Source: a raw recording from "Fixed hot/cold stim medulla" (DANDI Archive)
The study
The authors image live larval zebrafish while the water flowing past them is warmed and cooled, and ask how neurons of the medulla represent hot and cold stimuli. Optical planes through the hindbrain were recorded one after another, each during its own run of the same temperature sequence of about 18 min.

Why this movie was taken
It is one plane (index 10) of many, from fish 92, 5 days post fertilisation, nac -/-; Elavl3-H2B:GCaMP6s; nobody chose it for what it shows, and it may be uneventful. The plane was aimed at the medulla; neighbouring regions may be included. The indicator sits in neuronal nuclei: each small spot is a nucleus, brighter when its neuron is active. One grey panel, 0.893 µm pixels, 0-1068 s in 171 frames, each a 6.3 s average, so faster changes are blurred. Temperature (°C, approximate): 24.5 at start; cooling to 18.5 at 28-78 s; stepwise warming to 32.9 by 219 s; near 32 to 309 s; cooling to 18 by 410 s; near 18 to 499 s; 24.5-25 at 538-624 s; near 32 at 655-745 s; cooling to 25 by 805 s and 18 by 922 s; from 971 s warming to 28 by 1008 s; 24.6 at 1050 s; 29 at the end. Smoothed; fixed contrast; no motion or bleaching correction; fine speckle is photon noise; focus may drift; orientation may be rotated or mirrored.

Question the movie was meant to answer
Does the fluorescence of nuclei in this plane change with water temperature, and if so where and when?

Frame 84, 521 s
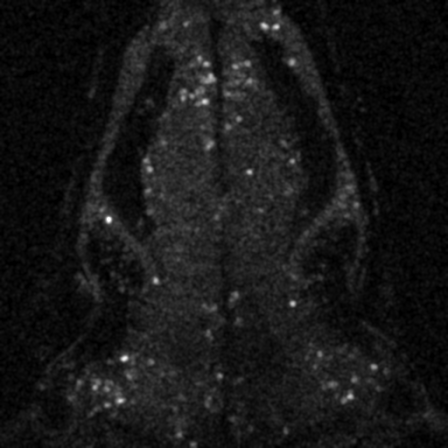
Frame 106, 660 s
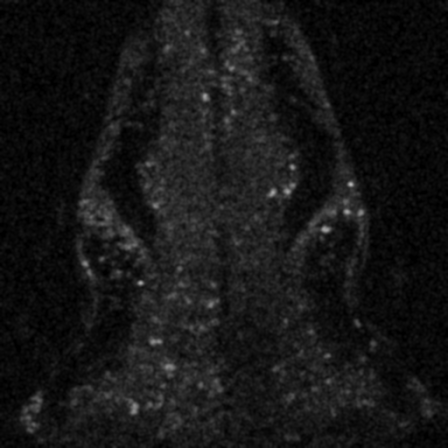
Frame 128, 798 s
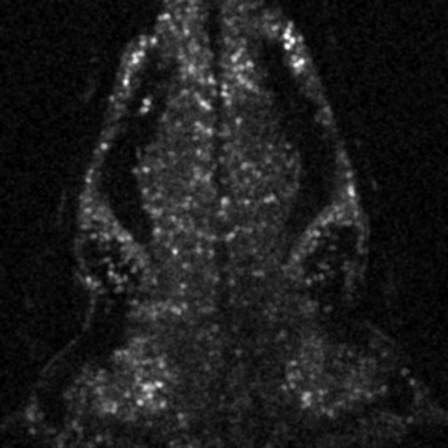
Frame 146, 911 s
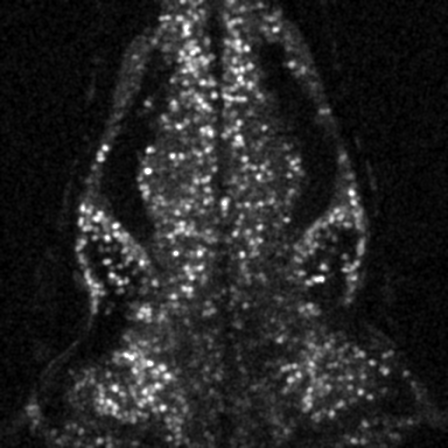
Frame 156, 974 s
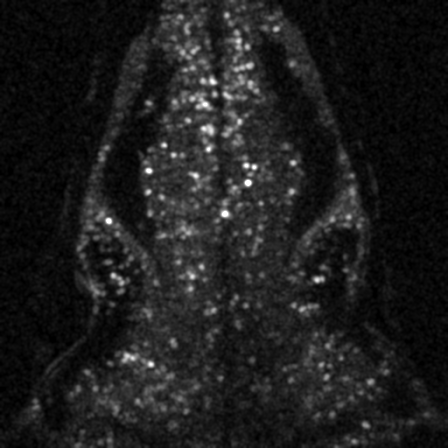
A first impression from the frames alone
Medial groups may report the direction of temperature change, dimming during warming even when the water is cold. Seen: the groups dim as warming starts at 144, 635-641 and 1055-1062 s and brighten during the cooling at 1030-1049 s. They are also dim at 515-521 s, when the water is warming but still near 22 °C, and recover by 547 s once it settles near 25 °C. Heat level alone does not predict the low at 521 s. Inference: warming-rate suppression, perhaps with cooling-driven excitation, on top of a tonic rate. The weak signal on the 32 °C plateau shows that level also matters. The 521 s low may also include loss of cold drive and a small depth shift.

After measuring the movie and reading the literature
Warming-linked dimming is mostly the focus shifting
Paired cells near the midline of a young zebrafish's brainstem dim as the water warms, but warming also slides the microscope's focus onto other cells, which explains most of the dimming; a smaller part left after correction was clear in only this one recording.

What is against the focus reading comes first. After matching frames on plane position, the medial nuclei are still dimmer while the water warms: 26 of 34 frames, mean -0.26 log, lower in 6 of 7 ramps; with a second matching, 16 of 17 nuclei. The 521 s dip also survives matching (-0.42 to -0.60 log). Volumetric imaging, the test this needs, cannot be run here.

The brightness changes themselves are real. The group falls from 1.34 to 0.16 between 131 and 157 s, dips to 0.57 at 521 s, falls to 0.11 at 653 s, recovers to 1.03 at 1042 s and ends at 0.13.

Most of this is the imaged plane moving through the brain. At 24.8 °C the nuclear pattern is almost unrelated to plane 12 of the same fish (0.29; mirrored control 0.21). At 653-680 s it resembles plane 12 (0.59) more than its own earlier pattern (0.44), and on the 144-163 s ramp the two matches cross as the cells fade. In the 5 of 7 warming ramps that end above 28 °C, the group falls strongly and the plane-12 pattern appears; in the 2 that end near 24.5 °C there is no net fall. A plane index from quiet pixels away from the group predicts its signal with held-out R2 0.82, against 0.55 for temperature and its rate. The same index fails, as it should, for cold-activated nuclei (-0.06 and -0.16), whose activity temperature does predict (0.71 and 0.82). Per nucleus the picture is less clean: the index wins in 11 of 17, and temperature terms add something in 6.

Direction alone also fails. Cooling through 24.9 °C leaves the group at 0.35, against 0.97 at the same steady temperature, in step with the plane index; and the fall before 624 s starts before warming does.

What remains is a residual dimming of about a quarter during warming. It is weaker in nuclei elsewhere in this plane (-0.12 log, 10 of 17) and is absent in plane 12, fish 94 and fish 85, with a weak hint in plane 15. It reverses on the last ramp. It may be a small neural effect, imperfect matching, loss of cold drive or temperature acting on the indicator; these were not separated.

Seen: the dimming and the change of imaged plane. Inferred: the reason the plane moves. Untested: any thermal mechanism. The claim covers this plane of fish 92; the raw dimming with plane loss also appears in 4 of 4 other usable movies. The nearest opened paper reports axial shifts distorting apparent tuning in mouse imaging. No source paper was found; the record warns of focus drift.

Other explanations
1. Warming suppression as a small part under the focus effect. For: the matched tests above; nuclei elsewhere show less (-0.12 log, 10 of 17). Against: not clear in 0 of 4 other movies; the 1050-1068 s ramp has the opposite sign (+0.21); the matching is imperfect, temperature itself was not matched, and two warm frames (628 and 998 s) coincide with local background flashes. As a real neural component in this plane about 25%; as the main cause about 5%.

2. Loss of cold drive on warming from 18 °C. For: some nuclei brighter in the cold switch off at 502-527 s, e.g. (192,147) 2.93 to 1.03 and (118,237) 1.31 to 0.44. Against: residual dimming also occurs on ramps from 24 and 28 °C. About 30% as a contributor at 521 s.

3. Temperature level (tuning near 24-25 °C). For: adding temperature terms helps 6 of 17 nuclei. Against: 0.35-1.0 at the same 25 °C in step with plane index. Plane-12 nuclei seen in this movie at 29-32 °C have amplitude 0.39-0.43 at texture gain 0.56-0.68, about what focus predicts, but that test is weak. About 10% as main cause.

4. Cooling-driven excitation. For: focus-matched cooling frames average +0.14 log above steady ones (47 frames, significance not tested). Against: 0.35 during the main cooling. About 5% as main cause.

5. Indicator brightness falling with temperature: cannot bring in plane-12 nuclei; may contribute to the residual.

6. Bleaching or saturation: the signal recovers to 1.03 at 1042 s; at most 1.7% of pixels saturate.

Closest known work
PMC7318612 (passages opened) is the nearest opened for the main reading: in mouse two-photon imaging, axial shifts of several microns alter ROI intensity, and correcting them substantially changed correlations with running speed. Same: stimulus- or behaviour-locked axial shift mimicking tuning. Different: mouse synapses, running, and an anatomical second channel. What is left is only that a water-temperature protocol in zebrafish does it too, a caution rather than a discovery.

PMC4843090 (passages opened) is the nearest opened for the first reader's idea: insect cold receptors excited by cooling and inhibited by warming. Same response type; different animal and peripheral cells.

PMC8456632 (not opened; abstract): temperature and larval zebrafish exploration, behaviour.

Work on heat-responsive neurons in larval zebrafish is recalled from memory, not found in the searches, and so only a lead.

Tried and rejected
- Lateral shift alone: range about -4.5 to +4.7 px, corrected; dimming persists.
- Coarse anatomy as a depth measure: too blunt.
- A check failed on a software argument.
- Pure temperature or dT/dt regression: held-out R2 0.52 and -0.19.
- Plane-12 nuclei followed in this movie as a depth-matched test: local match 0.52-0.61, biased peak search, weak.
- Plane 12's own warm frames against plane 15: 0.21-0.22, no better than the mirrored control 0.19-0.20, so the step from plane 12 onwards was not shown.
- My first reading, that focus removes the 521 s dip, was rejected after matching.
- Raw data: this is one optical plane, not a projection. The 6.3 s averaging can blur moving cells within a frame but cannot make changes lasting tens of seconds. Lack of axial correction in the source recording is what lets focus mimic activity. Gamma was undone only approximately, and saturated nuclei are compressed.
- Anatomical identity of the group not determined.

